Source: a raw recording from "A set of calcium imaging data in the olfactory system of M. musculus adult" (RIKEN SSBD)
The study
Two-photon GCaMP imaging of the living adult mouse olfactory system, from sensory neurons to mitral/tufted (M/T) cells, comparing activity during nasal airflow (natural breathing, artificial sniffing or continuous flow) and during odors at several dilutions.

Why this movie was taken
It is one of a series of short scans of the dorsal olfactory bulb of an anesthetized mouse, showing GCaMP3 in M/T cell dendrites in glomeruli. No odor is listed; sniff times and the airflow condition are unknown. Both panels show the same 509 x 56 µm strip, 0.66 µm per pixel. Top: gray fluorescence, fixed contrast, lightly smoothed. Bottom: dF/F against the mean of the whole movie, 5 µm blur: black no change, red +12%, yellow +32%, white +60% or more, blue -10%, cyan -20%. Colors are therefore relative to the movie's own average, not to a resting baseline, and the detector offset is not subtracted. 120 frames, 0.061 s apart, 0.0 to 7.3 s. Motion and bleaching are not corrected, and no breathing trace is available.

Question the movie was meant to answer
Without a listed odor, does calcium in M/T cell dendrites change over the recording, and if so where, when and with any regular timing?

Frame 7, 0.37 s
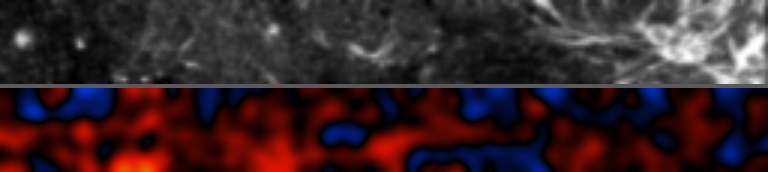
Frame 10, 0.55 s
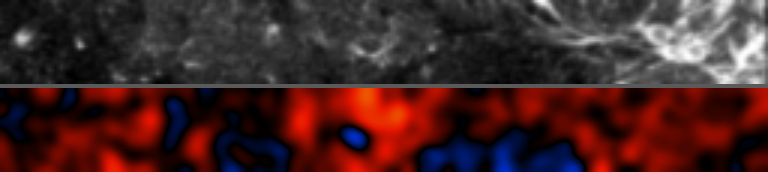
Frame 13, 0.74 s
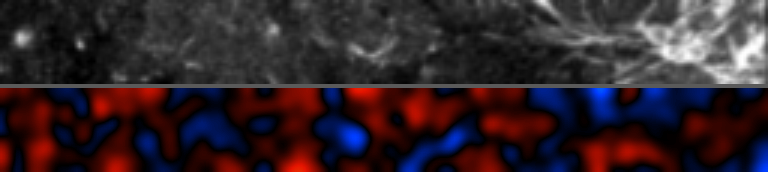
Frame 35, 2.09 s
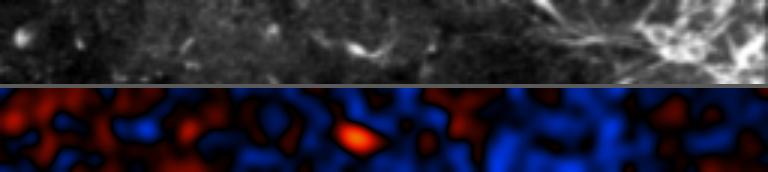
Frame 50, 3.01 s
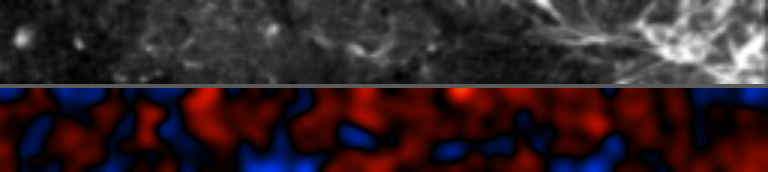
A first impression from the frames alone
One M/T process switches slowly between low and high calcium every 2.8-3.0 s, independently of its fibre and tuft. Seen: the process is low at about 0.3-1.2, 3.2-3.9 and 6.0-6.9 s. It is high at about 1.4-2.4 and 4.2-5.3 s and is rising at the end. The kymograph shows the changes happening in place, and the raw panel shows this fibre end brightening at 1.66-2.27, 4.54-4.78 and 7.30 s while the other limb stays steady. Known: mitral cells in slices can alternate bursts and silence through membrane properties. Inference: this may be intrinsic bistability or slow bursting of one identified cell in vivo without listed odor, lasting about eight breath-like cycles per period. Two full plateaus and one onset cannot prove periodicity. Slow network input or a local dendritic plateau remain possible.

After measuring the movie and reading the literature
One nerve-cell process brightens twice without odor
In an anesthetized mouse's olfactory bulb, one tiny stretch of a nerve-cell branch had two one- to two-second calcium surges and the start of a third while most of its surroundings stayed nearly steady, but one 7-second recording of one process cannot show whether this repeats like a clock.

First, what could not be tested: there is no longer recording, breathing trace, calcium-insensitive dye, cell identity or drug block. Rhythm and cause therefore stay open.

What is seen is one process, in one of four movies, with two complete surges and one onset. A spot about 10-12.6 by 6 um brightens from 1.3 to 2.6 s and 4.1 to 5.6 s, and rises again as the movie ends. Peaks are 86% and 71% above the preceding troughs. The raw panel shows it, so averaging is not its origin, although the blue lows are partly made by comparing with the movie mean. Measured shifts predict a change of about 0.5%. Axial motion is unlikely, as neighbours stay steady, but is not excluded.

The description needs narrowing. The spot rises in about 0.2 s and falls in 0.8 s, with unequal peaks; the second has a short plateau. That fits bursts seen through a slow indicator better than switching between two fixed levels. The tuft and far limb do not follow. The adjoining bend does, about half a second later (partial r 0.53), so independence from the whole fibre is not supported.

Rhythm is undecided. The two intervals, 2.64 and 2.82 s, are alike. Simple noise rarely gives such an autocorrelation (0.4% or less), which favours the first reader. Random trains of similar bursts with three onsets give it in 2-10% of draws and intervals as alike in 12-30%; picking this site from 21 weakens it further.

Across four movies a strict detector found 23 compact surges at 21 sites and none of reversed sign. Only 2 of 21 sites surged twice, the other 5.0 s apart. Surges are thus common in these four scans; this repetition is not. The other fields differ, so the process itself cannot be followed.

The nearest paper opened reports mouse mitral cells in slices bursting for about 2 s at about 0.3 per second. Anesthetized rat mitral cells burst over minutes, and anesthesia lowers glomerular activity, so transfer to this animal is uncertain. What would be new is a similar timing in one process in vivo. The source paper could not be read.

I favour ordinary spontaneous burst-like surges (75%); a true intrinsic rhythm is about 10%. Minute-long scans with a breathing trace and reference dye, then receptor block, would decide.

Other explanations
1. Intrinsic bistability or pacemaking near 2.8 s, about 12%. For: intervals 2.64 and 2.82 s; autocorrelation 0.55 exceeds random single-transient trains in 99.6-99.8% and AR(1) noise in all draws. Against: with random burst-shaped trains that also show three onsets, 1.8, 2.9 and 9.5% match the autocorrelation (refractory 1.0, 1.5, 2.0 s), and 12, 16 and 30% match the intervals; choosing the best of 21 sites brings this to 0.31-0.88 as an upper bound. Unequal surges; one process.
2. Slow synaptic or network drive, about 30% as driver, compatible with the main reading. For: own glomerulus r 0.33; the bend follows by 0.49 s. Against: left glomerulus 0.04, surround steady.
3. Calcium event confined to one dendritic compartment, about 15%. For: falls to 0.13-0.16 at 10 um. Against: a dim gap means the spot and fibre may be separate objects or leave the plane; the lagged bend argues against full confinement.
4. Focus change or motion, about 5%. Against: constant profile, steady neighbours, predicted effect about 0.5%. For: r 0.40 with sideways shift of 0.1 pixel; axial motion cannot be excluded without a reference dye.
5. Display: blue "lows" are rest below an average lifted by surges. The surges are in the raw panel too (raw against color r 0.96).

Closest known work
Nearest opened: PMC11275187 (passages), mouse mitral cells in slices: bursts 2.1 s at about 0.3/s (range 0.04-0.45/s). Same: length and rate. Differs: patch recording in slices. Left as new: such timing seen as calcium in one process in vivo, if it is a mitral/tufted burst at all.
PMC8982644 (opened): rat mitral bursts and silences, partly intrinsic; slices.
PMC4254087 (opened): mitral cells in anesthetized rats burst for about 122 s, asynchronously; much slower than here, which counts against simple transfer of the slice result. Cites Heyward 2001 for bistability.
PMC7244196 (opened): infra-slow calcium rhythm in accessory-bulb mitral dendrites in vivo; other bulb, glomerulus-wide.
PMC10023654 (opened): spontaneous calcium transients in adult-born juxtaglomerular cells, awake.
PMC3578271 (opened): no spontaneous neuropil transients except with deep breaths; counts weakly against, but used dye and pooled neuropil.
PMC6597857 (opened): ongoing and inhalation-linked mitral/tufted activity.
PMC13116878 (opened): basal glomerular activity, mostly suppressed by anesthesia and similar within a glomerulus; counts weakly against.
PMC3432043 (opened): breath-linked membrane oscillations. PMC8664379 (opened): tufted-cell bursts, slices.
PMC6762867 (Heyward 2001): not available.

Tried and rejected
Registration, profile, ring, gradient and repeated-frame checks: none explains the surges. Exponential fits were unstable and are not used. The first interval null (8-15%) assumed rates; replaced by burst-shaped trains (a check was a failed script). Simple noise nulls rejected randomness at 0.4% or less but lack realistic surge widths and three-onset conditioning. Breathing: process-to-tuft band correlation 0.28, surge onsets at varied phases in 3 onsets; without a breath trace no coupling claim. Looser detector: reversed-sign events 7, 3, 1, 1 against 19, 20, 9, 8.

